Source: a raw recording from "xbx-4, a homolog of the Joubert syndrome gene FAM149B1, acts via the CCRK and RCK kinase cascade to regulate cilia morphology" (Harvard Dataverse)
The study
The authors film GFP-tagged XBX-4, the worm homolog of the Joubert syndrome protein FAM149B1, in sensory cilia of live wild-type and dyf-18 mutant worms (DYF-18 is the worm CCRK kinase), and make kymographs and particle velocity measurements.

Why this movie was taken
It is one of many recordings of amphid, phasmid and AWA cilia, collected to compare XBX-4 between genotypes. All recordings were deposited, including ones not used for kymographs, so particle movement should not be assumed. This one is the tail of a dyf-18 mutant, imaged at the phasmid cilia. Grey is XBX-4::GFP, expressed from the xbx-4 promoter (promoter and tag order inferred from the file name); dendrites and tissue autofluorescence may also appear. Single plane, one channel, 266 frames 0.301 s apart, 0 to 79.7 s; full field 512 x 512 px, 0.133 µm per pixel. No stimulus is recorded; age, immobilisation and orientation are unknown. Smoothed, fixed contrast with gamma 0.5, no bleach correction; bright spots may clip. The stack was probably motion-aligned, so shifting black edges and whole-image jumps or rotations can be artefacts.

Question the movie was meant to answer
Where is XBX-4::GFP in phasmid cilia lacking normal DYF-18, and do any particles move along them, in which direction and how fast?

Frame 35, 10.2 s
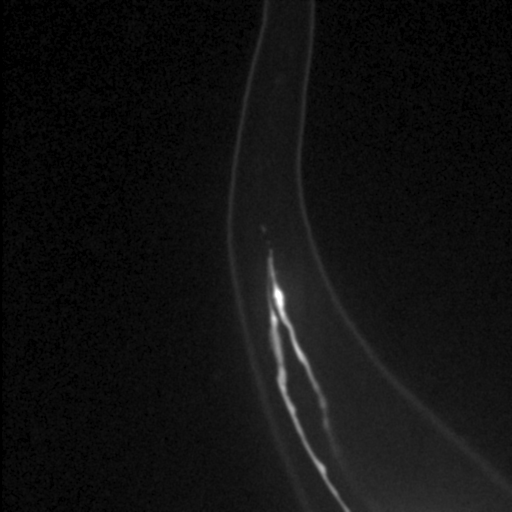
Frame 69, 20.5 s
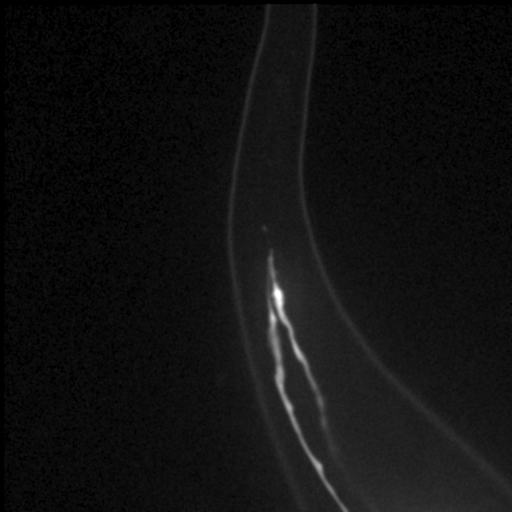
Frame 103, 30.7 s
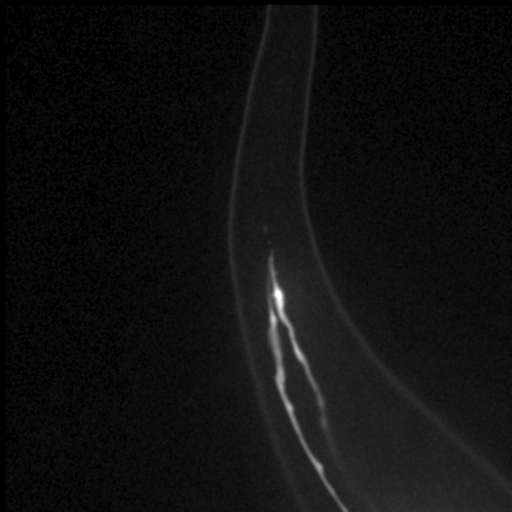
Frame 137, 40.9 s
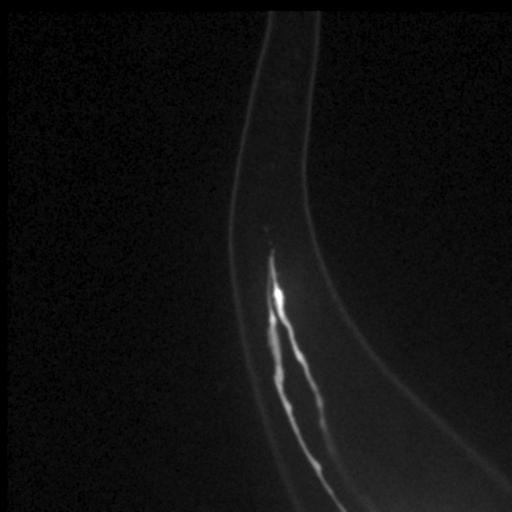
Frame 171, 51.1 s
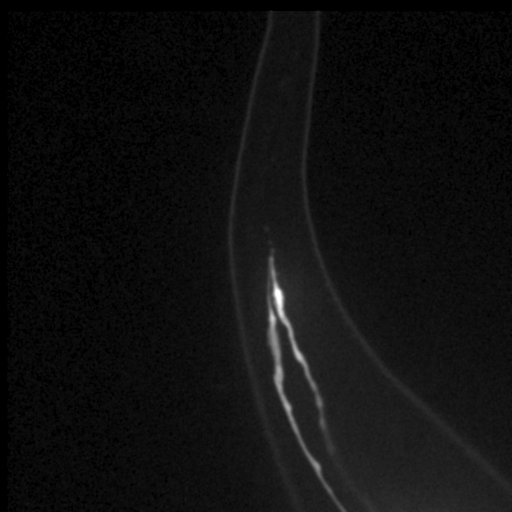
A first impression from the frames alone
XBX-4 particles move tipward repeatedly but much more slowly than normal anterograde IFT. The notes follow at least six faint XBX-4::GFP excesses moving toward the tail tip at about 0.2 to 0.35 µm/s, over several micrometres each. Examples run at 5-17, 43-50, 48-63, 56-75 and 63-78 s. Wild-type anterograde IFT usually runs at about 0.5 to 1.3 µm/s. One direction, similar speeds and a still tail after 43 s argue against diffusion or drift. The particles could be XBX-4 on IFT trains slowed by loss of DYF-18, trains pulled only by kinesin-II under load, or XBX-4 that binds trains intermittently, so that its apparent speed is an average of riding and pausing. Each is only about 10% above local signal and cannot be seen in the contact sheets alone.

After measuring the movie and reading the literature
Slow tipward XBX-4 packets in dyf-18 mutant cilia
In this mutant worm, clusters of the cilium protein XBX-4 crawl towards the tip of a tail sensory cilium at about 0.2 to 0.4 micrometres per second, roughly three times slower than in one normal worm but less than two times slower than in a second, so the mutation cannot be blamed from these movies alone.

First, what could not be tested: whether the moving packets are IFT trains (no marker), whether DYF-18 loss is the cause (two wild-type animals, four mutants, overlapping speeds), and whether faster or baseward particles are also present (my method did not recover injected 1 µm/s tracks).

Phasmid cilia are supplied by intraflagellar transport (IFT): kinesin-2 motors haul trains from base to tip. DYF-18 (CCRK) belongs to a kinase pathway controlling cilium length, and XBX-4 regulates DYF-18 (PMC9391949). The first reader saw XBX-4::GFP moving tipward slowly in this dyf-18 tail.

That movement is there. Kymographs from re-registered, gamma-corrected frames show oblique bands confined to the cilium beyond the last bead. In the left cilium four of six tracks are secure, all after 45 s when the region is still to about a quarter pixel; they run at 0.27-0.37 µm/s with 8-12% contrast. Ensemble estimates agree: 0.22-0.23 µm/s, then 0.32-0.36 further out. Tipward scores exceed baseward ones three- to five-fold, and dendrite, cuticle and offset lines show nothing comparable. Against this, the first 122 frames gave no usable proximal speed, the 6-19 s track barely exceeds the dendrite's best template, and the right cilium is hardly above its null. The filtering is symmetric in direction, so it cannot create a tipward bias, but it favours slow tracks; eye-seeding of single tracks does too.

'Much slower than normal' is only partly supported. By the same method wild-type _199 gives 0.74 then 0.94 µm/s, and _208 0.38 then 0.58. Of the other three dyf-18 tails, _161 is slow (0.25, 0.32), _153 is mixed (about 0.4-0.5 with one very fast event), and _174 is unreadable. So two of four mutants are clearly slow, and single tracks from _161 (0.47) and _208 (0.48) overlap.

The best explanation is XBX-4 riding anterograde IFT trains that are slow in this animal, with about even odds that genotype rather than animal condition is responsible. The nearest opened paper shows kinesin-II in wild-type phasmids moving at 0.1-0.35 µm/s only across the first ~1 µm (PMC11043347); here slowness continues over ~7 µm. Packets do not consistently spread, though one of the four secure tracks widens, so stop-and-go binding is not excluded.

The record states that the authors quantified particle velocities in wild type and dyf-18; their paper could not be opened. The motion is real but probably an expected answer to the question the movies were made for. Blind, per-animal scoring of all raw phasmid movies, with an IFT-B marker, would decide.

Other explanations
1) Animal condition (anaesthetic, temperature, mounting). For: large spread within both genotypes, with overlap. Against: the two clearest slow animals are both mutants. ~40%; not testable, conditions unrecorded.
2) Intermittent binding of XBX-4 to normal-speed trains; detachment lowers kinesin-II's apparent speed (PMC11043347). Packet FWHM in the four secure tracks, first to second half: 1.20-1.20, 1.40-1.20, 1.13-1.20, 0.86-1.20 µm; no consistent spreading, but one of four widens and resolution is coarse. ~20%.
3) Kinesin-II-only hauling. Untested: no motor marker. Recalled kinesin-II-only speed is ~0.5 µm/s, above this. ~20% as contributor.
4) Drift, bending, alignment. Could affect tracks before 38 s; cannot explain those at 45-78 s, with still controls. <3% for those.
5) Projection: single plane, so only foreshortening applies; the cilium runs ~7-8 µm in plane, so a threefold error would imply >20 µm length. <3%.
6) Kymograph processing: lateral averaging, high-pass and smoothing are symmetric in direction and gave no tracks on controls, but the high-pass and common-mode subtraction suppress fast, synchronous and static signal, so slow tracks are favoured. Cannot make the tracks; can hide faster ones. Possible.
7) Transition-zone crawling only: tracks extend ~7 µm. <5%.

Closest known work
Nearest paper opened: PMC11043347 (by passages). Same: phasmid cilia, slow start at 100-350 nm/s then acceleration, apparent slowing by detachment. Differs: wild-type IFT components, no dyf-18, no XBX-4, slow zone only ~1 µm. Left as new relative to it: slow XBX-4 packets over ~7 µm in a dyf-18 cilium, which the source's own velocity data may already contain.
PMC8692433 (source, not openable): same protein, genotypes and measurement per the record.
PMC9391949 (passages): DYF-18 upstream of DYF-5, XBX-4 regulates DYF-18; no speeds in the passages read.
PMC13126320 (passages): xbx-4 behaviour; no transport data in the passages.
PMC3555793 (opened): MOK knockdown speeds up anterograde IFT in mammalian cells, opposite direction, MRK no effect.
PMC11217292 (passages): DYF-5 and OSM-3, cites Yi et al. 2018; no dyf-18 speed in the passages.
PMC12237634, PMC11412320 (passages): CCRK-MAK/CILK1 control of IFT turnaround.
PMC3888451 (Phirke 2011, CCRK-related kinase required for IFT per its title): not openable.
Recalled, unread: Yi et al. 2018; Burghoorn et al. 2007.

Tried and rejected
Time-chunk speeds were unstable; the left proximal window before frame 122 gave 3.00 µm/s, and right-cilium chunks had no clear direction. The first offset-line control returned NaN because the window was too long for slow speeds; redone. Dynamic-programming tracing jumped between tracks, replaced by fitted curves. Injected fast and retrograde tracks were not recovered, so no claim on their absence. The dark wedge at 19-36 s near the left bead falls in the period of alignment shifts; not interpreted. Packet-width test inconclusive. Searches found no open paper giving dyf-18 IFT speeds. Not run: matched optimised null for single tracks, blind scoring, raw-stack analysis (only the processed frames are available).

